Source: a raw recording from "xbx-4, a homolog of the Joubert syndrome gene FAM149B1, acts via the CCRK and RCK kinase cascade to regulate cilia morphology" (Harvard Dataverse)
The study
The authors examine XBX-4, the worm homolog of the Joubert syndrome protein FAM149B1, in sensory cilia of live C. elegans, in wild type and in dyf-18 mutants. DYF-18 is the worm CCRK kinase. The collection covers AWA, other amphid (head) and phasmid (tail) cilia, and was made for kymographs and particle velocities. All deposited recordings are included, whether used or set aside, so particle movement should not be assumed.

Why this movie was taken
It is one of the dyf-18 mutant recordings of cilia of the AWA olfactory neuron, in the head. Grey is XBX-4::GFP (488 nm), expressed from a gpa-4-derived AWA promoter (promoter and tag order inferred from the file name). Dendrites and tissue autofluorescence may also appear. Single plane, 512 x 512 px, 0.133 µm per pixel; 300 frames, 0.301 s apart, 0 to 89.9 s. No stimulus is recorded; age, immobilisation and orientation are unknown. Frames were lightly smoothed and shown at one fixed contrast (gamma 0.57), without bleach correction; the brightest spots may clip. The stack was probably motion-aligned, so shifting black edges and whole-image jumps or rotations can be artefacts.

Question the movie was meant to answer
Where is XBX-4::GFP in AWA cilia of a dyf-18 mutant, and does any of the signal change position over time, and if so in which direction and how fast?

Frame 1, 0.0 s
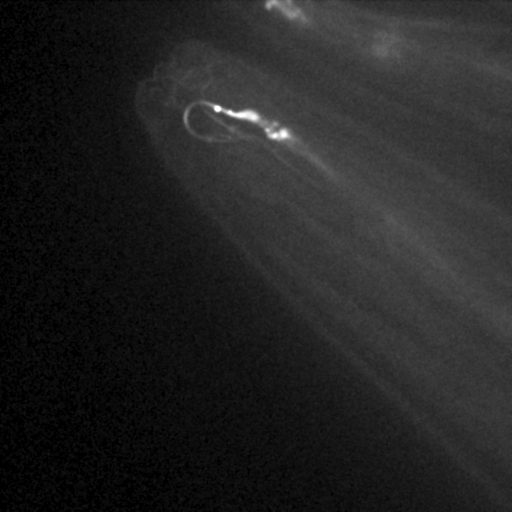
The AWA olfactory neuron sends a dendrite to the nose, where its cilium carries odour receptors. In wild type, other work describes a tree of fine microtubule-supported branches (PMC3965213). Kinesin motors drive intraflagellar transport (IFT) toward the ciliary tips and dynein drives the return. DYF-18/CCRK acts with the MAK-family kinase DYF-5 to restrain cilium length and shape AWA's branched cilium, and loss of either elongates cilia (PMC9391949). The recording asks where XBX-4 goes in a dyf-18 mutant, and whether any of it moves.

Here XBX-4::GFP is concentrated unevenly in the proximal part of the ending. A faint dendrite arrives from the posterior and meets a lumpy cluster, followed by an elongated swelling and a compact bead some 9 µm from the cluster. The ciliary base could lie at the cluster or farther forward; no base marker settles it. Beyond the bead the cilium continues as a thin, dimmer filament that curls near the nose in a loop roughly 5 µm across and turns back posteriorly. A second faint strand runs inside the loop and on behind the cluster, beside the dendrite. So XBX-4 still enters distal cilium, though the curled shape suggests overgrowth or misguidance. The bright pools could reflect stalled transport, membrane swelling or overexpression. A second bright ending lies outside this head's outline, so it more probably belongs to another animal than to the contralateral AWA. One frame cannot show movement.

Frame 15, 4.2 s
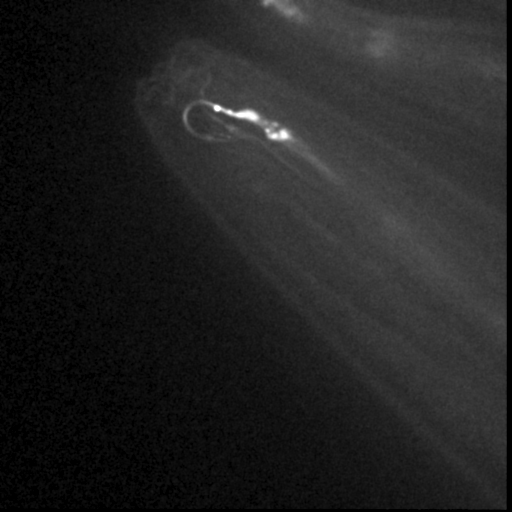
XBX-4 in this mutant ending is already on the move past its bright stores. A faint brightening leaves the bead at about 0.8 s and travels toward the tip, lying roughly 2.3 µm along the loop by 4.2 s, a speed of about 0.4 µm/s. That is below the 0.55 to 1.2 µm/s reported for C. elegans kinesin-II or OSM-3 alone (PMC3112216), but its direction and steady progress fit a kinesin-driven IFT train. It differs from the surrounding filament by only a few per cent, so it is easily missed in single frames.

The cluster, elongated swelling and bead meanwhile keep their spacing to within about 0.1 µm. They are therefore not trains themselves; they could be tethered, jammed or filling swollen membrane, while feeding or passing on the cargo that moves.

The curled filament keeps its shape, as expected if microtubules support it. The faint specks on its returning limb show no progress. A faint strand between the loop and the nose shows more clearly, probably through a slight focus or tilt change.

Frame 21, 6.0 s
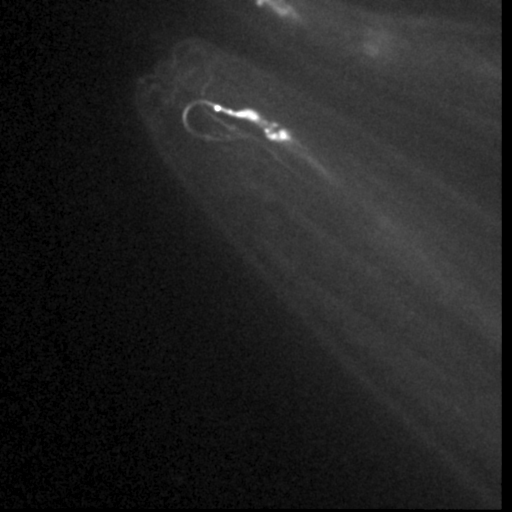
The train of XBX-4 that left the bead keeps advancing around the loop, from about 2.3 to 2.8 µm beyond it in 1.8 s. At roughly 0.3 µm/s this is slow for IFT, and so short a step would be hard to recognise without the movement on either side of it.

Behind it the cluster, swelling and bead keep their order and spacing to about 0.1 µm. Stationary stores and moving cargo therefore coexist in the same ending, which favours pools that are partly tethered or trapped in swollen membrane over a complete block of transport.

Along the returning limb, the specks noted at 4.2 s have given way to a smoother line, with no directed movement resolved; small focus changes or unresolved cargo could explain the difference.

The second bright ending shifts by roughly 0.6 µm relative to this cilium, matching the movement of the alignment border. It was nearly still on the camera while this nose moved, which favours another animal.

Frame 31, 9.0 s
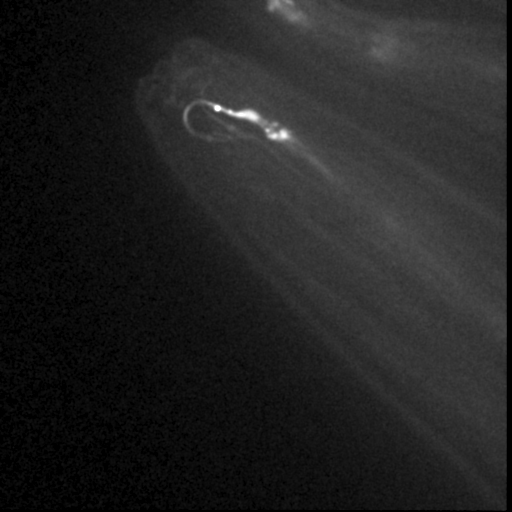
The AWA cilium carries its XBX-4 train farther out: the brightening reaches roughly 3.5 µm beyond the bead by 9.0 s, still at about 0.3 µm/s. Another, fainter brightening appears at the bead's distal edge near 7 s, so cargo seems to be released into the filament repeatedly.

The cluster, swelling and bead hold their positions relative to one another to about 0.1 µm. They are stores or trapped cargo beside a working transport route, though I cannot see whether the trains draw molecules from them.

The loop keeps its shape, while its returning limb dims and the strands toward the nose and behind the loop fade. This shared change fits a small focus or tilt shift better than XBX-4 leaving the filament, and no speck on the limb moves along it.

The second ending and the hazy tissue behind it shift together by about 1.1 µm relative to this cilium, more than the border's shift of roughly 0.7 µm. Some independent movement strengthens the case for another animal, without proving it.

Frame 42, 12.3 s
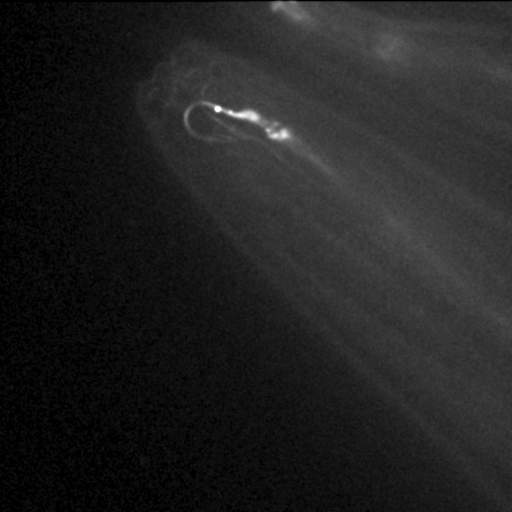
The first XBX-4 train reaches about 4.5 µm beyond the bead by 12 s and merges into the bright side of the loop, while a second is now resolved roughly 1.2 µm out near 10 s and 2 µm out by 12.3 s. Both move toward the tip at about 0.3 µm/s. Kinesin-driven delivery into the curled filament therefore continues in the absence of DYF-18, though slowly near the bead.

The cluster, swelling and bead hold their spacing for another 3.3 s, so retention of the large pools goes on alongside that traffic.

The thin strand between loop and nose, faded at 9.0 s, is distinct again, which supports a focus or tilt change over loss of XBX-4. The faint strand beneath the cluster, present since the start, runs posteriorly beside the dendrite. It could continue the returning limb or the strand inside the loop, which would make a long, misdirected branch, or belong to another process; nothing is seen advancing along it.

The second ending shifts by roughly 0.8 µm relative to this cilium, close to the border's shift, so mainly this nose moved.

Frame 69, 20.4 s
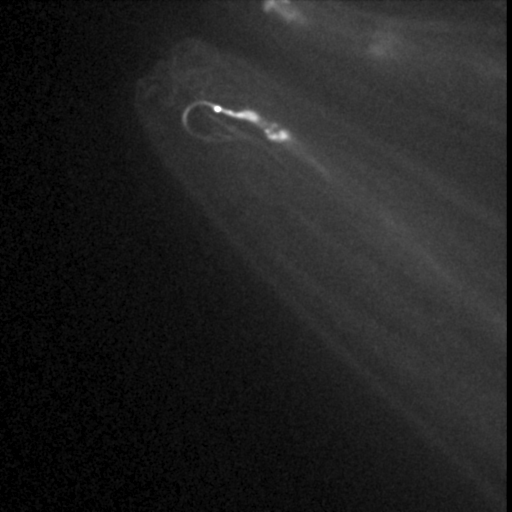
An XBX-4 train speeds up as it rounds the loop. It moves from about 2 µm beyond the bead at the start of this interval to 4.6 µm at 18 s and some 5.6 µm at 20 s, going from roughly 0.3 to 0.6 µm/s. In other C. elegans cilia, trains also start slowly through the crowded transition zone and then accelerate as they leave it and OSM-3 replaces kinesin-II (PMC11043347). The same could be happening here, which would put the bead near the ciliary base; drag in a crowded, swollen region is an alternative.

From about 17 s another brightening approaches the bead from the swelling side at roughly 0.35 µm/s, so cargo probably also passes through the proximal part. The bead is too bright to follow it through.

The cluster, swelling and bead keep their spacing to about 0.1 µm over 8.1 s. The strand beneath the cluster, the dendrite and the returning limb all weaken while the near side of the loop stays bright. With nothing advancing along the fading parts, slight tilt and bleaching are likelier than XBX-4 leaving them.

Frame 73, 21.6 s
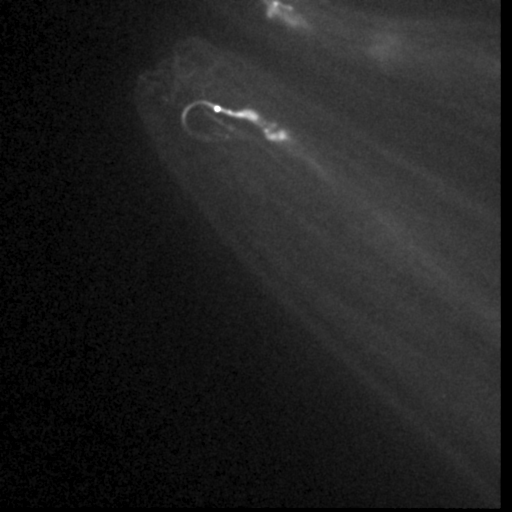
The mutant ending barely has time to show transport in 1.2 s. The brightening behind the bead edges closer to it and a weak one lies farther out on the loop, but neither advances by more than about half a micrometre, and the head is moving. This interval on its own neither supports nor weakens the trains seen before it.

The cluster, swelling and bead keep their order and spacing to about 0.15 µm, so the stores stay fixed.

The nose shifts on the camera as it did at about 6 s, probably from residual muscle activity in an incompletely immobilised animal. The cluster and returning limb dim together, and one small speck remains near the limb's posterior end. A head movement that tilts different structures out of focus explains this better than XBX-4 leaving the limb, and the speck does not move along it.

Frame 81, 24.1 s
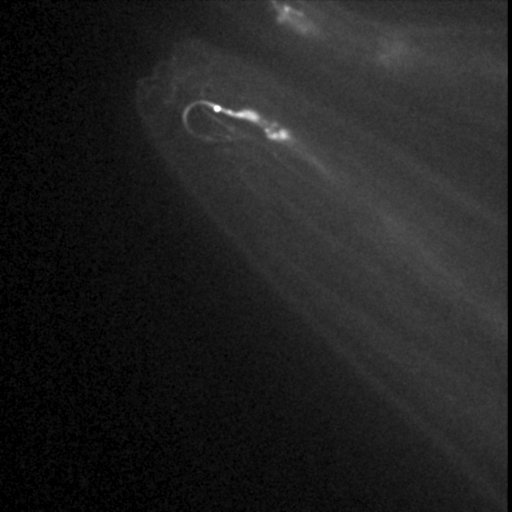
A new XBX-4 train emerges from the bead into the filament at about 24 s, just as the head recovers from its brief movement. It follows the brightening that was approaching the bead from the swelling side, which reached its proximal edge at roughly 23 s. The two are probably one cargo crossing the bead, but the bead's own brightness hides the passage.

The cluster, elongated swelling and bead keep their spacing to about 0.15 µm, so the stores themselves stay put.

The small speck on the loop's returning limb lies within roughly 0.2 µm of its position at 21.6 s, so it is probably a static deposit or a strand crossing rather than moving cargo. The dendrite and limb brighten again together after the head movement, as expected if they have returned to focus, and no particle advances along either.

The second ending and its hazy tissue shift by about 1.3 µm relative to this cilium, against about 1 µm for the border, so little of this needs independent movement.

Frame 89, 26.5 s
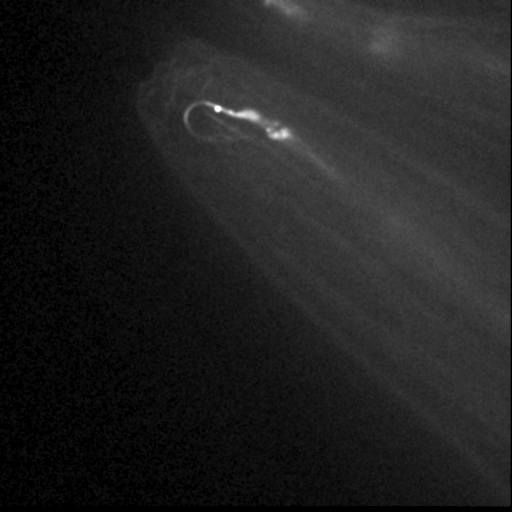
The new XBX-4 train creeps away from the bead, covering only about 0.5 µm in 2.4 s to lie roughly 1.2 µm out. At 0.2 µm/s it is one of the slowest parts of its journey and well below usual IFT speeds, so the stretch just beyond the bead seems to hold trains back. A transition zone, a local crowd of cargo or too few engaged motors could each do this.

The cluster, swelling and bead keep their spacing to about 0.1 µm.

The dendrite just behind the cluster is a smooth, faint streak, with no XBX-4 spot advancing along it. Resolvable cargo delivery from the dendrite is therefore not detected, though diffuse or dim supply could be missed. The speck on the loop's returning limb is less distinct while arcs at the nose sharpen; a tilt or focus change still fits.

The second ending and its haze shift by about 1.8 µm relative to this cilium, partly in a different direction from the border's roughly 0.8 µm shift. This strengthens the case for another animal.

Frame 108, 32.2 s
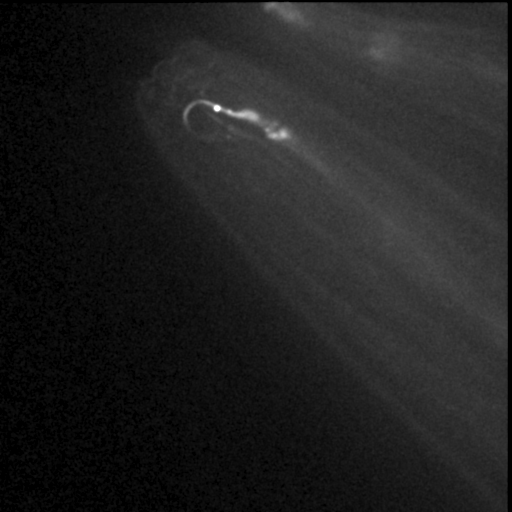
The clearest XBX-4 train so far accelerates around the loop. It reaches about 2.2 µm beyond the bead at 30.4 s and nearly 4 µm by 32.2 s, its speed rising from roughly 0.2 to 0.7 µm/s. Such a gain along one cilium resembles the hand-over in other C. elegans cilia, where trains leave the transition zone and faster OSM-3 replaces kinesin-II (PMC11043347). It shows that motors in this dyf-18 mutant can still move cargo at near-normal IFT speed once past the slow stretch.

The cluster, swelling and bead hold their spacing to about 0.1 µm behind it.

The returning limb dims and breaks up, leaving a small speck near its posterior end much as at 21.6 s. This recurrence without a path favours a static deposit or strand crossing. The strand beneath the cluster is briefly clearer near 27 to 28 s and then weakens, with nothing advancing along it.

The second ending shifts by roughly 0.9 µm relative to this cilium, close to the border's shift, so mainly this nose moved.

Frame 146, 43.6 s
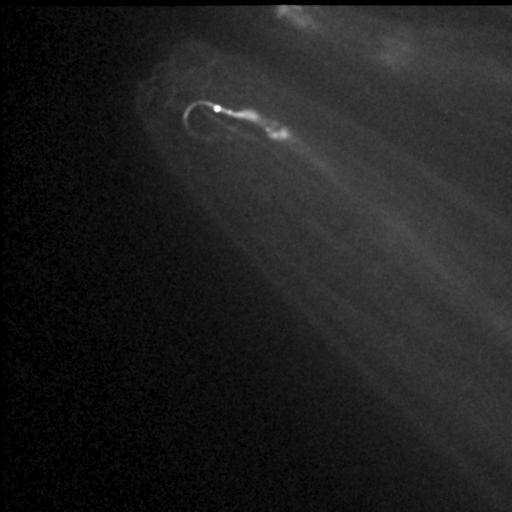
The cilium delivers one XBX-4 train and launches another. The first reaches about 4.6 µm beyond the bead at 33 s and 5.6 µm at 35 s, then is lost where the loop dims. A new train leaves the bead near 35.4 s and passes 2.2 µm at about 39.7 s and 4.2 µm by 43.6 s, speeding up from roughly 0.35 to 0.5 µm/s. Distal delivery is thus recurrent, and the acceleration along the loop is repeated.

The cluster, swelling and bead hold their spacing to about 0.1 µm over the same 11.4 s. The cluster is by now clearly dimmer and its lobes less crisp than at the start, while the loop is as sharp or sharper. A slow tilt of the focal plane plus bleaching accounts for much of this, so the dimming does not show that the pools are emptying.

The speck on the returning limb stays where it was. The strand inside the loop can be followed posteriorly below the swelling, so the strand beneath the cluster may belong to this second thin branch. Their connection is unresolved and nothing is seen moving along them.

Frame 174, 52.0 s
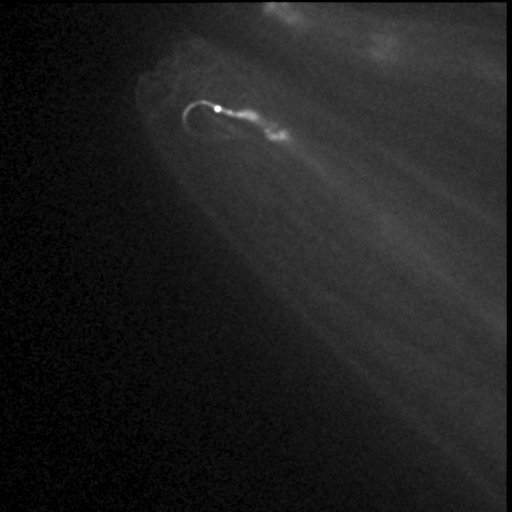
XBX-4 keeps leaving the bead for the loop. The previous train reaches about 5 µm out near 45.5 s, and a new, bright one leaves the bead at roughly 47.5 s and lies about 2.2 µm along the filament at 52.0 s. It moves at only 0.26 µm/s, again slow in the first stretch beyond the bead.

The bead, swelling and cluster hold position, as does a small spot about 1.6 µm behind the bead. This spot is as small as a train yet stays put, so local deposits and passing cargo coexist within a few micrometres.

The inner strand and returning limb fade, part of the cluster dims, and the nose shifts on the camera at about the same time, as it has roughly every 15 s. Head movement with a tilt of focus remains likelier than XBX-4 transfer between these sites. The dendrite carries no spot toward the cluster.

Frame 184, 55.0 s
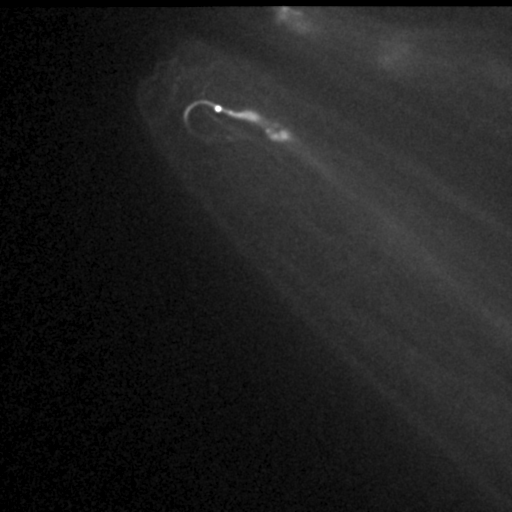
The bright XBX-4 train continues slowly around the loop, advancing from about 2.2 to just under 3 µm beyond the bead in 3 s, at roughly 0.25 µm/s. Unlike earlier trains, it has not sped up at this distance, so acceleration is common but not uniform; cargo load or motor number may differ between trains.

The cluster, swelling and bead hold their spacing to about 0.15 µm. The small spot behind the bead blends into the filament in this frame, but signal persists at its site and nothing is seen leaving it, so it remains a likely fixed deposit or local thickening.

The speck on the returning limb stands out again where it lay before, further supporting a static deposit or strand crossing. The limb and the dendrite both become slightly clearer after the head movement. With no spot advancing along either, a return to focus is likelier than XBX-4 delivery there.

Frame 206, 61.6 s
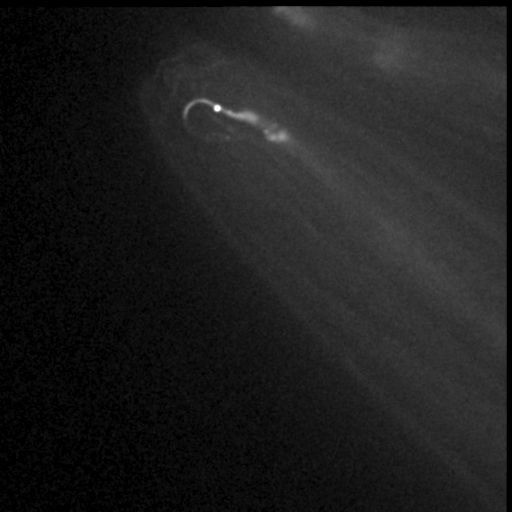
Two XBX-4 trains share the loop during this interval. The slower one nears 4.5 µm beyond the bead by about 61 s, and another leaves the bead near 57.7 s and reaches roughly 2.2 µm by 61.6 s, at about 0.3 µm/s. Successive departures about 10 s apart show that cargo enters the filament in separate trains rather than by even diffusion.

The cluster, swelling and bead keep their spacing to about 0.1 µm, turning together very slightly as the head moves. The stores thus stay fixed while the filament beyond them carries traffic.

The returning limb fades into a short row of faint specks. The most posterior lies where the recurrent speck was at 55.0 s, supporting a static deposit or strand crossing, and none of the others moves along the limb. Whether trains continue past the bend into the limb cannot be decided, because the limb is now too dim.

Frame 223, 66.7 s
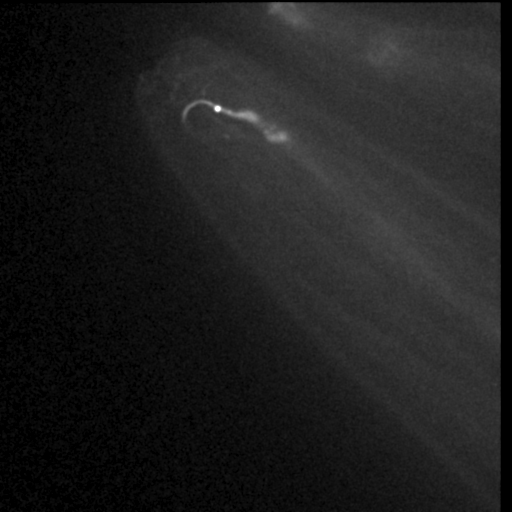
The XBX-4 train released at about 58 s accelerates round the loop, from 2.2 µm beyond the bead to 4.6 µm at 65 s and about 5.3 µm at 66 s. Its speed rises from roughly 0.3 to 0.7 µm/s, as for the train near 30 s. The slow start and faster finish therefore recur at about the same place, which points to a property of the cilium there rather than of one train.

The cluster, swelling and bead hold their spacing to about 0.1 µm.

The row of specks on the returning limb has faded to one, within about 0.2 µm of its earlier position, again favouring a static deposit or strand crossing. The dendrite and limb are fainter, and no spot advances along them. The nose is shifting again on the camera, as it did near 52 s, consistent with repeated small head movements that tilt the focus.

The second ending's haze shifts by about 0.8 µm, close to the border's shift, so this interval adds little evidence for its independent movement.

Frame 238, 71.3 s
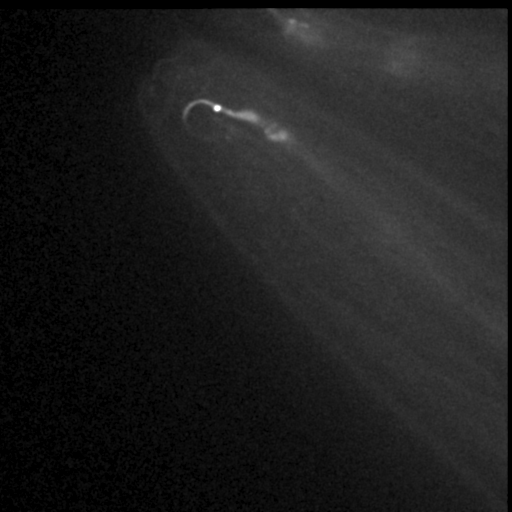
After the head movement, another brightening of XBX-4 is seen on the loop, advancing from about 2.2 µm beyond the bead at 69 s to roughly 4 µm at 71 s. Near 1 µm/s this is the fastest seen, though the focus was recovering as it appeared, so its speed is uncertain and its departure from the bead was not resolved. Its direction, toward the tip, matches the other trains.

The cluster, swelling and bead hold their spacing to about 0.15 µm.

The recurrent speck on the returning limb stays put, while the limb around it and the dendrite become slightly clearer. With no spot advancing along either, focus or tilt remains likelier than XBX-4 delivery there.

The second ending and its haze shift by about 2.6 µm relative to this cilium, roughly twice the border's shift. This supports independent movement, probably of another animal. That ending now resolves into small spots with a thin process leading forward, so uneven XBX-4 accumulation may not be unique to the first ending.

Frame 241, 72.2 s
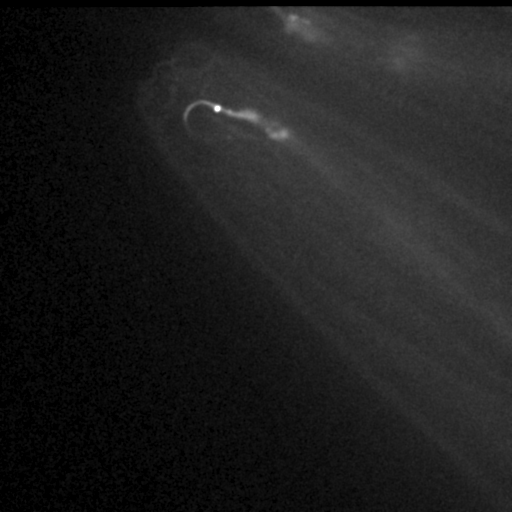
A fresh XBX-4 train is just separating from the bead's distal edge at about 72 s. In 0.9 s it travels too little to give a speed, so this interval shows only the departure.

The cluster and bead hold their separation to within about 0.1 µm while the line between them pivots by a degree or two, as expected from slight head movement rather than transport.

A small spot is distinguishable about 1.6 µm behind the bead, where it lay at 52.0 s, favouring a fixed deposit or local thickening. The returning limb dims slightly as fine nose lines become clearer, without any XBX-4 spot passing between these processes, so a small tilt or focus change remains the likelier cause.

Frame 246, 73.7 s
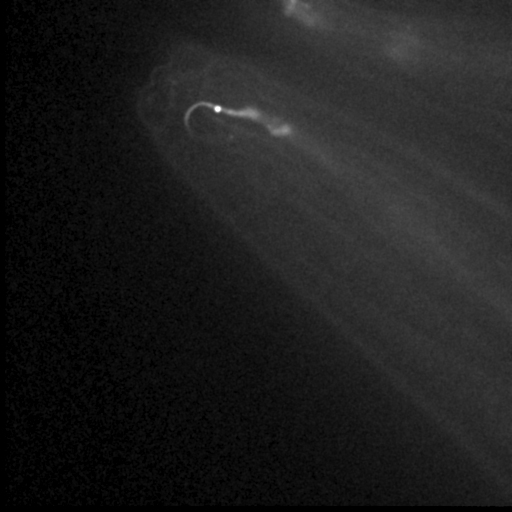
The new XBX-4 train edges away from the bead while the head turns. It reaches a little over 1 µm out by 73.7 s, at about 0.3 µm/s, again slow in this first stretch.

The cluster, swelling and bead hold their spacing to about 0.1 µm over the same 1.5 s. The line from bead to cluster pivots by about 4°, and the head's edge turns the same way, so this is a turn of the head, distinct from movement along the cilium.

The recurrent speck on the returning limb stands out more clearly and lies about where that turn would carry it, again favouring a static deposit or strand crossing. The small spot behind the bead blends back into the filament without a departure. Arcs at the nose also sharpen, so tilt or focus can explain both changes.

The dendrite carries no XBX-4 spot forward. The second ending shifts by roughly 1.6 µm, nearly all matched by the border's shift, so it adds little evidence for independent movement.

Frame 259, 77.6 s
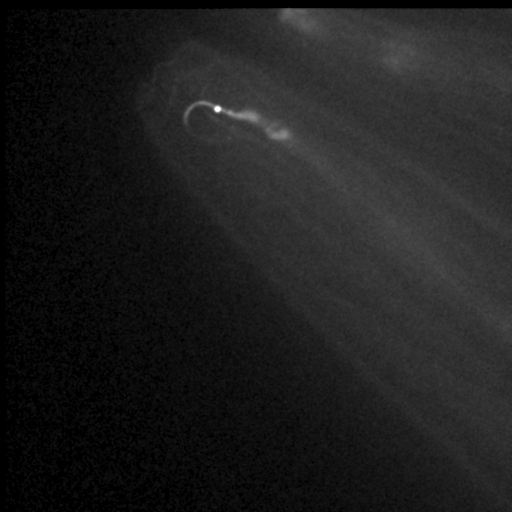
The XBX-4 train advances steadily outward as the head turns back, from a little over 1 µm to about 2.3 µm beyond the bead by 77.6 s. Its speed, near 0.3 µm/s, is that of most trains in this stretch and is measured along the filament, so the head's turn does not account for it.

The cluster, swelling and bead hold their spacing to about 0.1 µm. The line from bead to cluster pivots back by about 4°, and the dendrite and head edge turn with it.

A small spot again shows about 1.6 µm behind the bead, which strengthens the case for a fixed deposit or local thickening there. The speck on the returning limb also lies where the turn would carry it, and nothing is seen advancing along that limb.

The dendrite delivers no resolvable XBX-4 spot to the cluster; diffuse supply and exchange within the pools would be missed.

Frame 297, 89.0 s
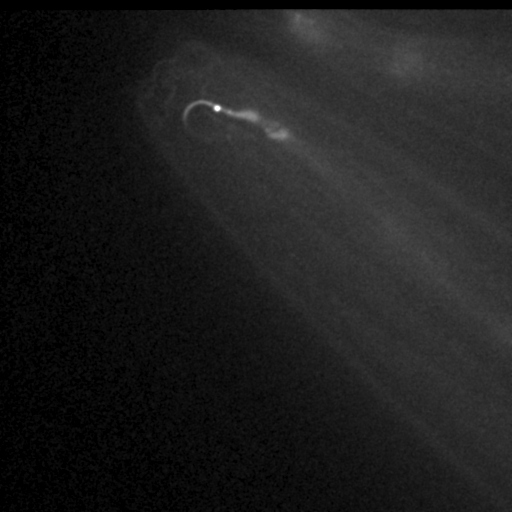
XBX-4 traffic into the loop continues to the end of the recording. The train that left near 72 s accelerates to about 0.75 µm/s and passes 4.6 µm beyond the bead at 80.7 s. Another leaves around 79 to 80 s, passes 2.2 µm near 84 s and reaches about 4.6 µm by 88 s, going from roughly 0.4 to 0.6 µm/s. XBX-4 thus still moves in directed, tipward trains without DYF-18, slowly at first and then faster. No returning train is resolved, and dim ones could be missed.

The bead remains about 9 µm from the cluster, as at the start, and the small spot behind the bead and the speck on the limb also hold position. These are stable pools or deposits beside moving cargo. The cluster has lost nearly two thirds of its starting brightness and its lobes have blurred, while the loop is sharper, so tilt and bleaching confound any change in amount.

The limb fades and the dendrite carries no resolvable spot; the nose shifts again near 85 s. Without a matched wild-type comparison, the slow start cannot be attributed to loss of DYF-18. The second ending shifts by about 1.4 µm, supporting another animal.

